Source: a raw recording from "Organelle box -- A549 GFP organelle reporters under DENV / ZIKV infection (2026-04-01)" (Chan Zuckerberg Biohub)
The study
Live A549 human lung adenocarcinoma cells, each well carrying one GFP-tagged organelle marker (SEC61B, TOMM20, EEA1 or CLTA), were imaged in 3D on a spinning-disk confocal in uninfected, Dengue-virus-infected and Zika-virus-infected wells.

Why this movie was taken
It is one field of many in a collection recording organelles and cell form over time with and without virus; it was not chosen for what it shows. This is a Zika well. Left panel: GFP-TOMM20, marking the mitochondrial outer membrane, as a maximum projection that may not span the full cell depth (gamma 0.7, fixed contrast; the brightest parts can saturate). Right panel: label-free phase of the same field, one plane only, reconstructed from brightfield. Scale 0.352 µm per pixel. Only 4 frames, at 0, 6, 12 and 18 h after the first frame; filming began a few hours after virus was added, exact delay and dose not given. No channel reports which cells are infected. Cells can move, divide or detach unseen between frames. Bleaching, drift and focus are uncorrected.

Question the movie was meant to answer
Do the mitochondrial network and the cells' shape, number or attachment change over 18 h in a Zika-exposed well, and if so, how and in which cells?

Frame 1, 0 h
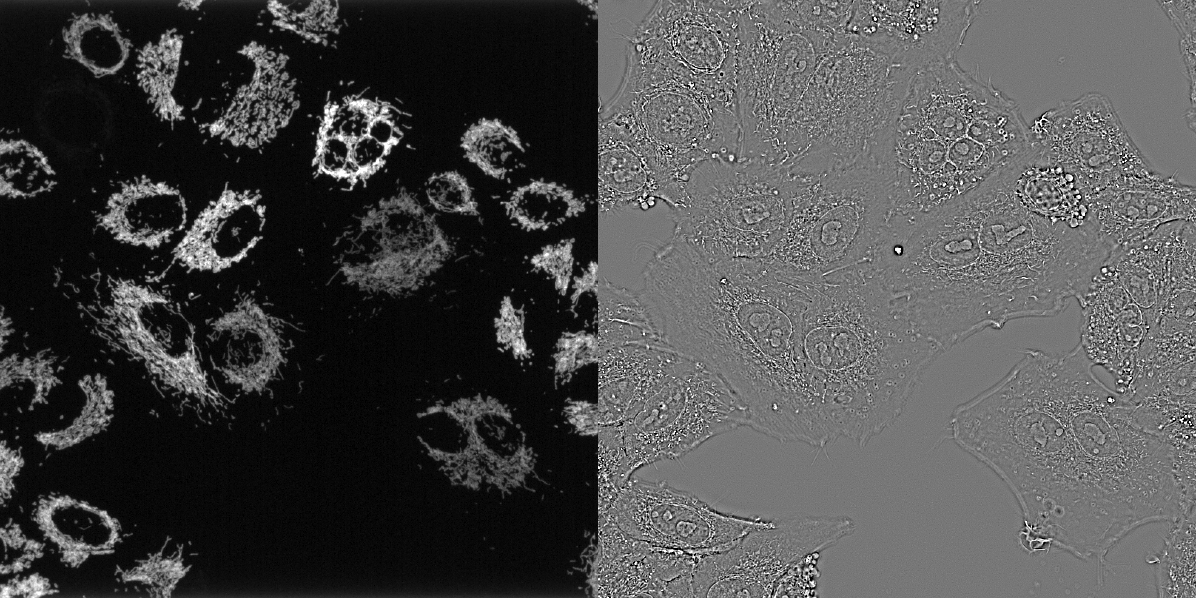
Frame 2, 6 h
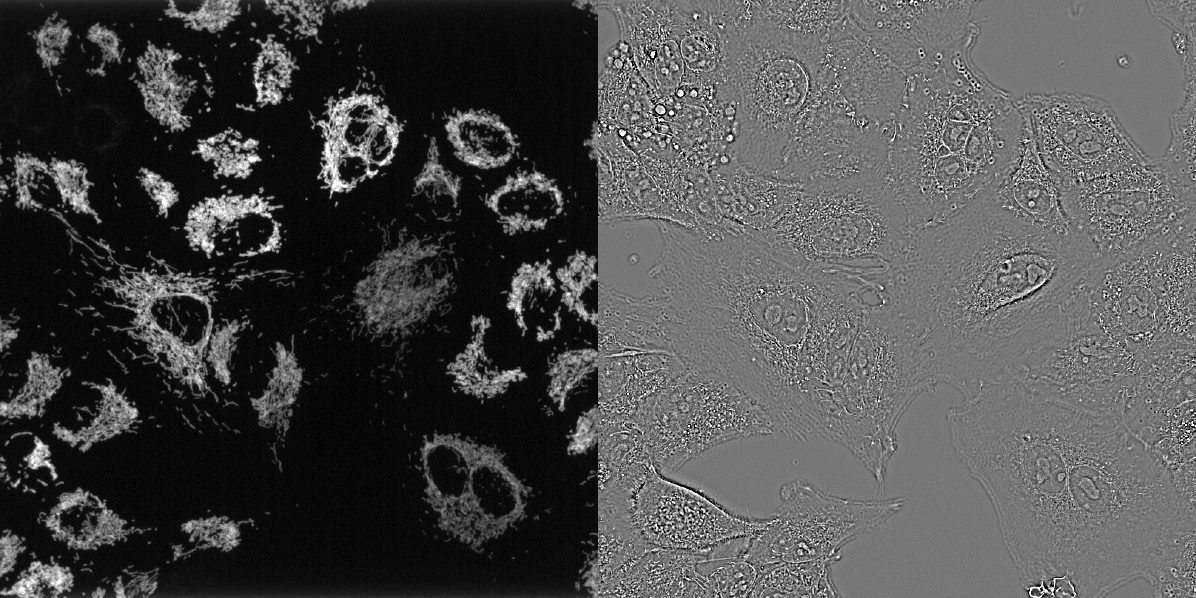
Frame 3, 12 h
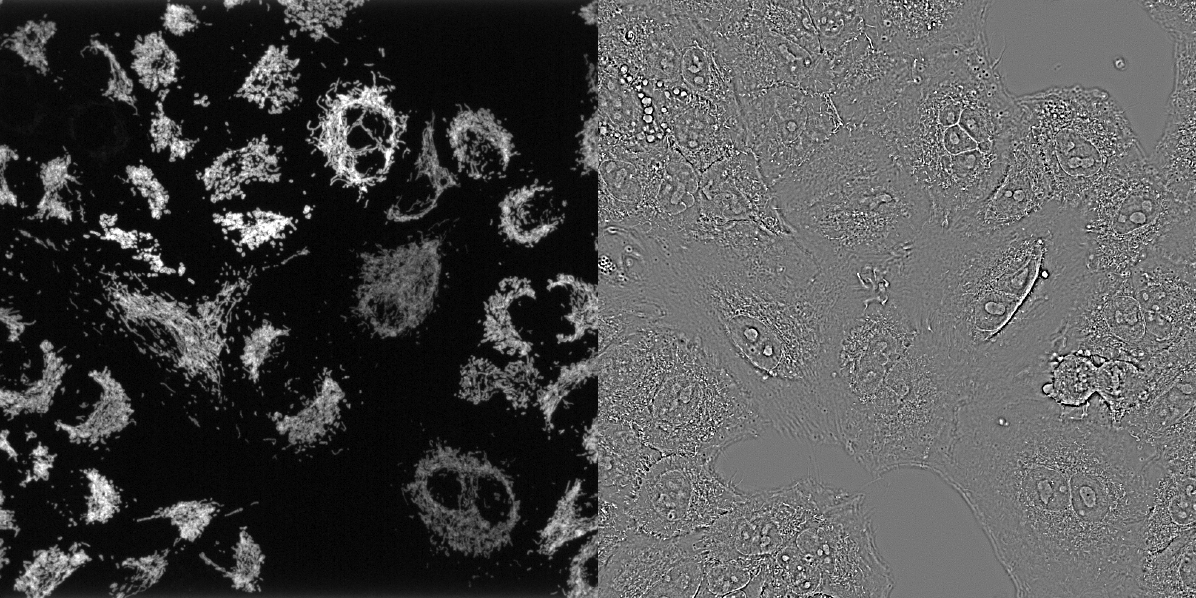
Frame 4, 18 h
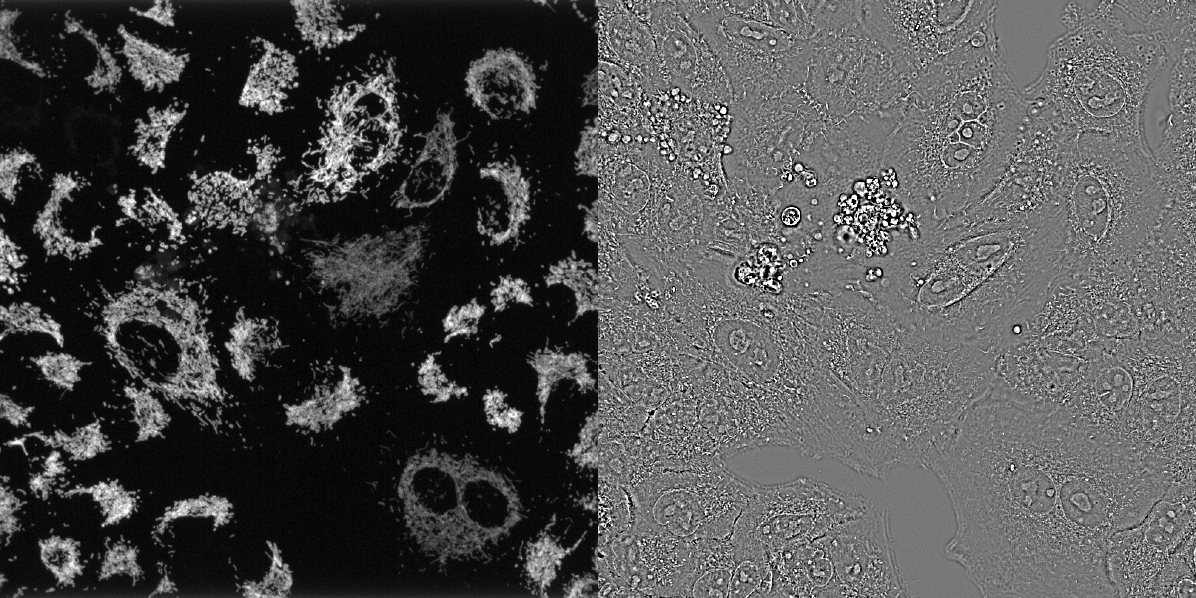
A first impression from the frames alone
A lens-shaped, refractile cell centre coincides with loss of the mitochondria-free nuclear window, lasting in one cell and reversing in another. Frames: the dim cell's central region takes on a narrow, high-contrast lens outline in phase from 6 h through 18 h, while its lamella stays broad. In the same frames its fine mitochondria run across the centre with no clear nuclear window. The long-filament cell shows a similar narrow outline only at 12 h, when its perinuclear ring has become oblique bundles. By 18 h the outline is gone and a wide nuclear oval is back. The notes record the bundles but not this pairing with phase. Inference: the nucleus and thick cell centre may be squeezed or lifted by aligned actin, by tension as gaps close, or by a neighbour crawling over or under, so that mitochondria pass above or below the nucleus. If so, cell mechanics rather than fission/fusion could explain this cell's network change. An overlapping second cell is the main alternative.

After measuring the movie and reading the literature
Flat two-nucleus cell bunches into a lens
In one Zika-exposed field, one of three large flat cells followed gathered its two nuclei into a narrow, refractile lens while its mitochondria stayed spread on both sides; the claimed link between such an outline and loss of the mitochondria-free nuclear area did not hold up.

The tests that would settle this, z-stacks and nuclear, membrane and actin channels, could not be run. What can be seen is narrower than the first reading.

In 1 of 3 large flat cells followed, the dim binucleate cell right of centre, two broad nuclei at 0 h come to lie inside a narrow, sharply outlined lens at 6, 12 and 18 h. Mitochondria continue on both sides of its edge. At 6 h the whole lens (232 µm2 by automatic fit, up to 355 by hand) is smaller than the two nuclei had been (361 by fit, 411-416 by hand), though barely in the worst pairing. At 12 h the comparison depends on the method, and at 18 h the lens is larger. The nuclei of a binucleate neighbour do not shrink in the same frames (394, 478, 510 µm2 at 0, 6, 18 h), which argues against a field-wide focus change.

The claimed pairing with loss of the nuclear window fails more often than it holds. Mitochondrial signal over one of the dim cell's nuclei does rise (0.27 to 0.72-0.87 of its surroundings), but the other had no clear window before the lens (1.05), and faint windows remain later. In the long-filament cell the 12 h outline follows a narrowed nucleus (aspect ratio 2.24, otherwise 1.2-1.5), not the cell centre, and its window persists (0.44). Its return to a wide oval at 18 h is real. A Dengue dim cell has a weakened window without a lens, with an uncertain nuclear position. Maximum projection could itself weaken a window by adding mitochondria above or below a nucleus.

I favour local bunching and thickening of the cell centre (about 55%), as the field's open area falls from 20% to 3%. Thickness is inferred. An overlapping second cell remains possible (about 25%): it would need two nuclei to replace two others unseen, but only z-stacks can exclude it. Actin, tension and neighbours as the driver are untested, and nothing links the event to Zika.

By eye, 0 of 5 other movies showed an equal case, a coarse search. The record reports no findings and no paper was found. The nearest opened work is PMC4177564, which shows nuclear footprint following cell spreading and actin compression; mitochondria lying above and below nuclei under confinement are described in PMC12396426. What remains is one striking cell of a familiar kind.

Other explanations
1) A second cell above or below (about 25%). For: lens edge resembles a cell border inside a wider mitochondrial field; nuclear windows are weak. Against: only two nuclei are seen at each time, so another cell would have to bring two while the dim cell's two go out of view; GFP is somewhat lower over the lens nuclei (rank 0.05-0.17), suggestive only. Not excluded. 2) Phase plane or reconstruction (about 10%). For: one plane; a tall or shifted object can gain contrast; one uninfected movie has a gross focus failure at 6 h. Against: three frames, ordinary neighbours. 3) Retraction before death or mitosis (about 10%). Against: spread filaments, sharp nucleoli, no blebs over at least 12 h. PROJECTION: the maximum projection alone could produce the weak window, since mitochondria above or below a nucleus, or in an overlapping cell, are added into it; it cannot produce the lens, which is in phase. Frames 6 h apart hide order and duration. The lens-window pairing is best treated as unproven, possibly chance.

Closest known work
NEAREST: PMC4177564 (passages opened): cell and nuclear projected areas are coupled during spreading and detachment, and actin fibres compress the nucleus. Same: changing nuclear footprint. Different: mesenchymal stem cells, no mitochondria. Left as new: at most one binucleate A549 cell whose nuclei bunch while its mitochondria stay spread. PMC10576810 (passages opened): disturbed actin cap, taller (about 12 against 8 µm) rounder nuclei in cancer cells; no mitochondrial pattern. PMC12396426 (passages opened; commentary on Ghose et al., primary paper not opened): under confinement mitochondria gather above and below the nucleus and indent it; imposed confinement differs. PMC7381349 (passages opened): Zika increases mitochondrial fragmentation in RPE cells; different phenotype. PMC13378562 (abstract only): wrinkled lamina in polyploid giant cancer cells.

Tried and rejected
Nuclear-area time course: dropped, faint outlines and differing fits. Footprint loss at all times: dropped; only 6 h holds under both methods. Firm window statistics: only suggestive, hand-placed ellipses with wide jitter. Dengue dim cell as a clean counter-example: weak, nucleus hard to place after 0 h. Field-wide focus drift as sole cause: unlikely, control nuclei do not shrink. Virus effect: no infection reporter, one cell.

